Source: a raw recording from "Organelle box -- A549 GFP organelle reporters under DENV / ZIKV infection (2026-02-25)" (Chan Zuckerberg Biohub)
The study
Live human A549 lung adenocarcinoma cells, each well carrying one GFP-tagged organelle marker, were imaged in 3D on a spinning-disk confocal every 6 h under Dengue virus, Zika virus or no infection (two control wells).

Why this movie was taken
It is one field of uninfected control well A5, part of a collection for comparing organelles and cell shape with and without virus; it was not chosen for any event. Left panel: GFP-tagged GOLGA2, a Golgi marker, as a maximum projection that may not span the whole cell depth, reduced in size, gamma 0.7, fixed contrast; the brightest parts can saturate. Only a minority of cells on this plate appear to carry the tag. Right panel: the same field in label-free phase, reconstructed from brightfield, one plane. No nuclear or infection channel is shown. Scale 0.352 µm per pixel. Only 4 frames, at 0, 6, 12 and 18 h after the first frame, so cells can move, divide or detach unseen between them. Bleaching, drift and focus are uncorrected. Fields of one well may overlap and are not independent replicates.

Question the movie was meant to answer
In uninfected cells, what do the Golgi signal, cell shape and cell number look like over 18 h, and do they change?

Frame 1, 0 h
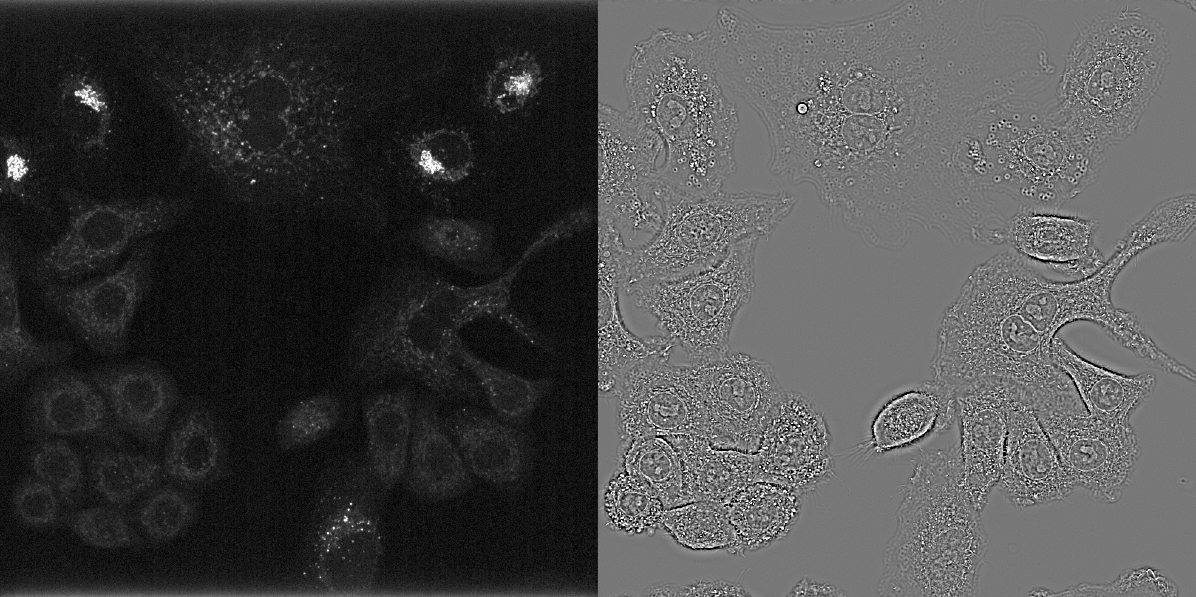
GOLGA2 (GM130) is a matrix protein on the cytoplasmic face of the cis-Golgi, where it helps tether vesicles arriving from the ER and supports the linking of stacks into a ribbon. In interphase cells, dynein moving along microtubules normally gathers that ribbon beside the centrosome; the ribbon comes apart at mitosis and reforms afterwards. Dengue and Zika viruses remodel the ER and mature through the Golgi, so these uninfected A549 cells show how much Golgi and cell shape vary without virus.

At the start, four cells hold one compact, intensely GOLGA2-positive Golgi, as expected for an intact interphase ribbon. Two lie against one side of the nucleus, one overlies its nucleus, and the fourth belongs to a cell at the field edge whose nucleus cannot be seen. A fifth cell, low in the field, has no compact Golgi but carries scattered puncta over and around its nucleus. Weaker specks of the same kind fill the very large, flat binucleate cell, so these may be dispersed Golgi or autofluorescent lysosomes; neither cell is a secure example of Golgi dispersal. Most other cells show only faint cytoplasmic signal around dark nuclei, probably autofluorescence or very low expression, so their Golgi cannot be judged. The two nuclei of the large flat cell suggest an earlier failed cytokinesis or fusion.

The cells form loose epithelial islands with open substrate between them, leaving room to spread, migrate and divide. No cell is clearly in mitosis, though two thick, partly rounded cells could be near it.

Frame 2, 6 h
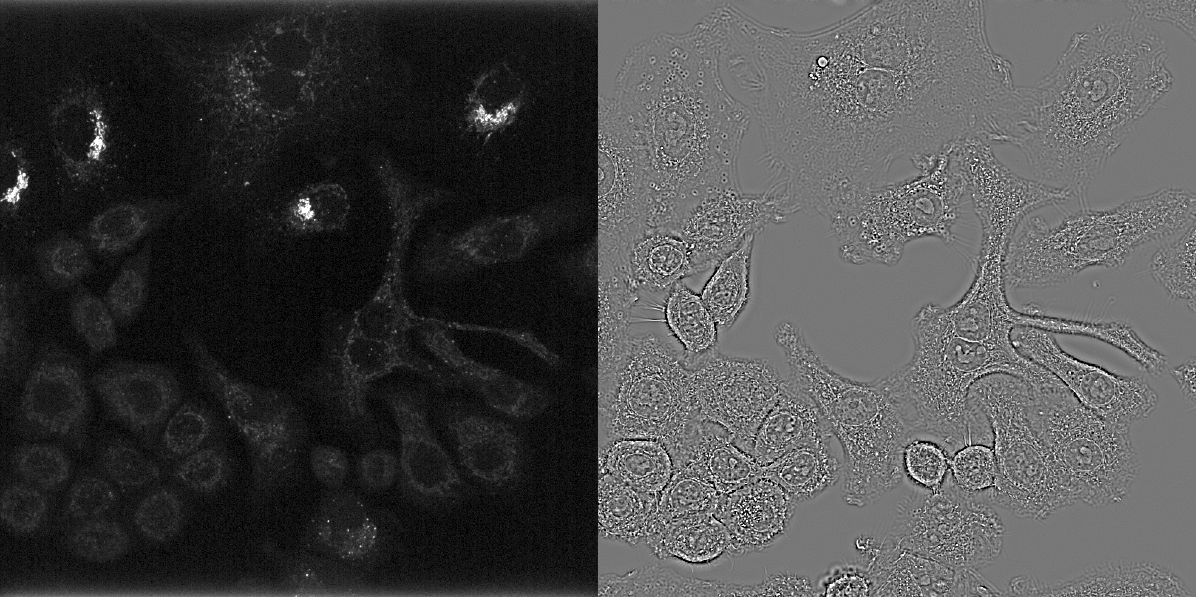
The uninfected cells are moving and probably dividing while their Golgi ribbons stay beside the nucleus. Four strongly GOLGA2-positive cells persist, but three ribbons are now more curved or elongated along the nuclear edge, so ribbon shape varies without virus. The fourth ribbon stays compact. Its cell has apparently crawled almost 50 µm toward the open gap, with the Golgi on the nuclear side facing its net displacement. In other migrating cells, centrosome and Golgi orientation can direct secretion forward; that is only a guess here.

The low cell, if the same one, still holds scattered puncta around an interphase-like nucleus, making brief mitotic scattering a less likely explanation. Its puncta have become fewer and dimmer, as have the specks in the large flat cell, while the four strong Golgi have not clearly faded. That shared loss fits bleaching or turnover of autofluorescent granules at least as well as a dispersed Golgi.

Small, rounded neighbours now sit in pairs at the right island's edge, where a narrow neck still joins them, and in the left group, suggesting recent divisions, although their mothers cannot be traced across 6 h. The faint branched cell, also binucleate, has swung out a long new arm, presumably by actin-driven protrusion and retraction of older ones.

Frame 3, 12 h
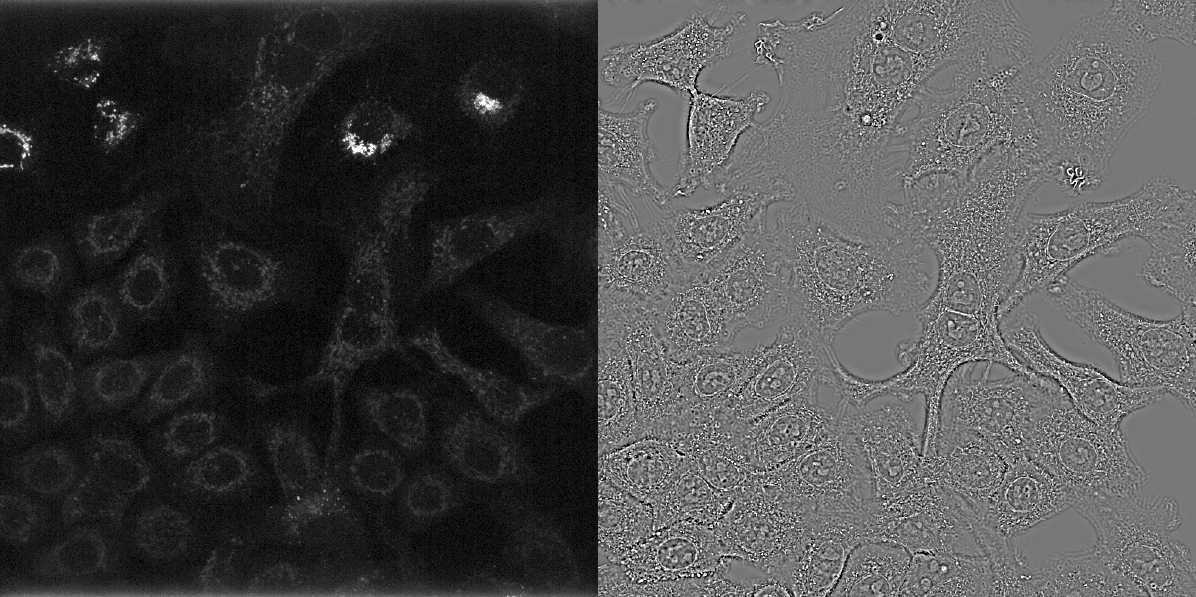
The upper-left GOLGA2-positive cell has probably divided. Its single curved Golgi has been replaced by two clusters, each in one of two smaller angular cells still touching at a narrow contact. Both Golgi are broken into separate puncta around the nucleus, fitting daughters that inherited mitotic fragments and have not fully relinked a ribbon. Mitosis itself fell between frames, so a neighbour migrating in remains possible. Fragmentation alone does not prove it, because the undivided cell at the field edge has also changed: its ribbon now runs as a broken ring of pieces around an intact nucleus. Cells unlink the ribbon in G2 before mitosis (PMC10941482), so that cell may be preparing to divide, but this is a guess.

The cell that had crawled toward the gap has apparently reversed, moving about 30 µm back toward the large flat cell. Its Golgi now curves around the trailing side of the nucleus, which weakens my suggestion that the Golgi faces the direction of travel. The upper-right cell's ribbon has compacted instead, so ribbon shape changes both ways without virus.

The rounded pair appears to have flattened into the island, supporting recent division. Spreading and migrating cells have narrowed the gap, while the branched cell has reshaped its arms. Faint perinuclear rings look sharper, but focus could explain that.

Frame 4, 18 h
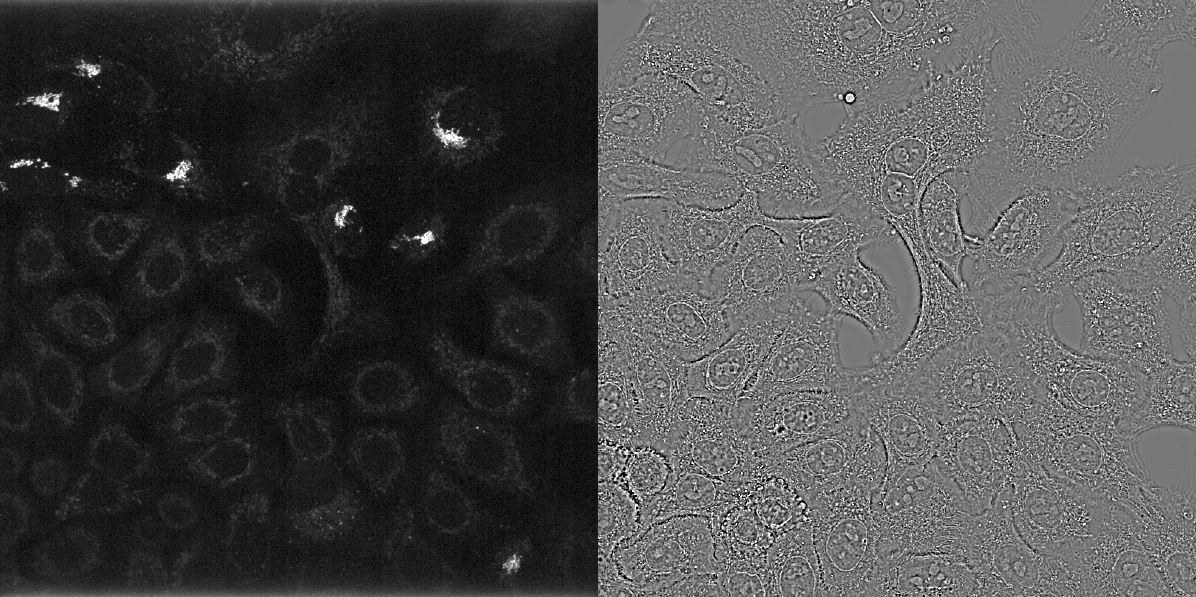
The uninfected culture keeps growing, and most of its labelled Golgi are compact. The upper-left daughters, if correctly followed, now hold denser, more continuous GOLGA2 clusters beside their nuclei, fitting the relinking of mitotic fragments and strengthening the division interpretation. At the left edge, one Golgi is instead strung out in pieces over about 25 µm along an elongated cell, so not every ribbon has gathered.

A second division probably occurred: the cell near the large flat cell, with one broad curved Golgi, is gone, and two small neighbouring cells, still joined by a narrow bridge, each hold a smaller juxtanuclear Golgi. Four positive cells now occupy the upper left instead of three, through arrival from outside or another division; the edge cell whose ribbon had opened into a ring is one possible mother. The positive cell at the lower right probably came from beyond the field edge, where a bright spot was just visible 6 h earlier. The upper-right cell's ribbon has extended along its nucleus again.

The branched binucleate cell has moved about 50 µm and lost most of its arms, leaving one long tail, probably through actomyosin retraction. Its neighbours have spread into much of the open space. Over 18 h, cells in the field rise from about 24 to about 45 and crowding increases while ribbons reshape, without general Golgi dispersal among the strongly labelled cells; the low cell's faint, fading puncta remain ambiguous.

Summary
GOLGA2 marks the cis-Golgi, which interphase cells normally gather as a linked ribbon beside the centrosome, take apart at mitosis and rebuild in the daughters. At 0 h, four strongly positive A549 cells held compact Golgi, while a fifth cell had scattered puncta of uncertain nature. By 6 h, three ribbons had curved or lengthened along the nucleus, one positive cell had crawled toward the gap, and small paired cells suggested recent divisions. By 12 h, one positive cell had probably become two, each with a fragmented Golgi; an undivided cell at the edge had also opened its ribbon into a broken ring, and spreading cells were closing the open space. By 18 h, the presumed daughters had denser clusters and a second positive cell had probably divided, while one edge cell's Golgi was strung out in pieces. Throughout, cells multiplied, spread and migrated, and a branched binucleate cell repeatedly rebuilt its arms.

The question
Partly answered. All four frames show that strong GOLGA2 signal usually stays beside the nucleus, while its shape varies between compact, curved and fragmented. Strongly positive cells number about four, four, five and eight; division probably explains part of the rise, and entry from outside the field some of it. Total cells rise from about 24 to about 45, again by division and entry, and open substrate falls from roughly 30% to about 4% of the field as the islands merge into a nearly continuous sheet. Cell shape is variable rather than steadily changing. Six-hour gaps make lineages uncertain, few cells carry the tag strongly, and saturation, bleaching and focus prevent a reading of GOLGA2 amount. One field cannot define the uninfected range: another field of this well held many more labelled Golgi, and one in the second control well almost none.

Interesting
1. Both binucleate cells, the large flat one and the branched one, keep two nuclei and do not visibly divide while the culture expands. They may be arrested after failed cytokinesis or fusion: in A549 cells, failed cytokinesis activates p53 and a p21-dependent arrest (PMC5287111), although primary fibroblasts can keep cycling as binucleates (PMC554097). Persistence is fairly certain; arrest is a guess, since 18 h may be less than one cell cycle. Test with a FUCCI reporter, p21 staining and longer imaging.

2. The presumed daughters' Golgi is fragmented at 12 h and denser at 18 h, which could be post-mitotic relinking or ordinary ribbon variation. The edge cell's broken ring at 12 h could be ribbon unlinking before mitosis (PMC10941482) or the same variation. Confidence is moderate for the first and low for the second. Image every few minutes with a chromatin marker, and measure linkage by photobleaching a Golgi enzyme.

3. The low cell's scattered puncta, without clear mitosis, could be a dispersed Golgi, stress, tagged protein in lysosomes, or autofluorescent granules. They dwindle over the movie together with the specks of the large flat cell, while the strong Golgi stay bright, which favours a non-Golgi source. Yet true dispersal may occur without virus: a giant multinucleate cell in the second control well carries bright, widely scattered GOLGA2 signal. Test by co-staining endogenous GM130, TGN46 and LAMP1, imaging untagged cells, and checking microtubules.

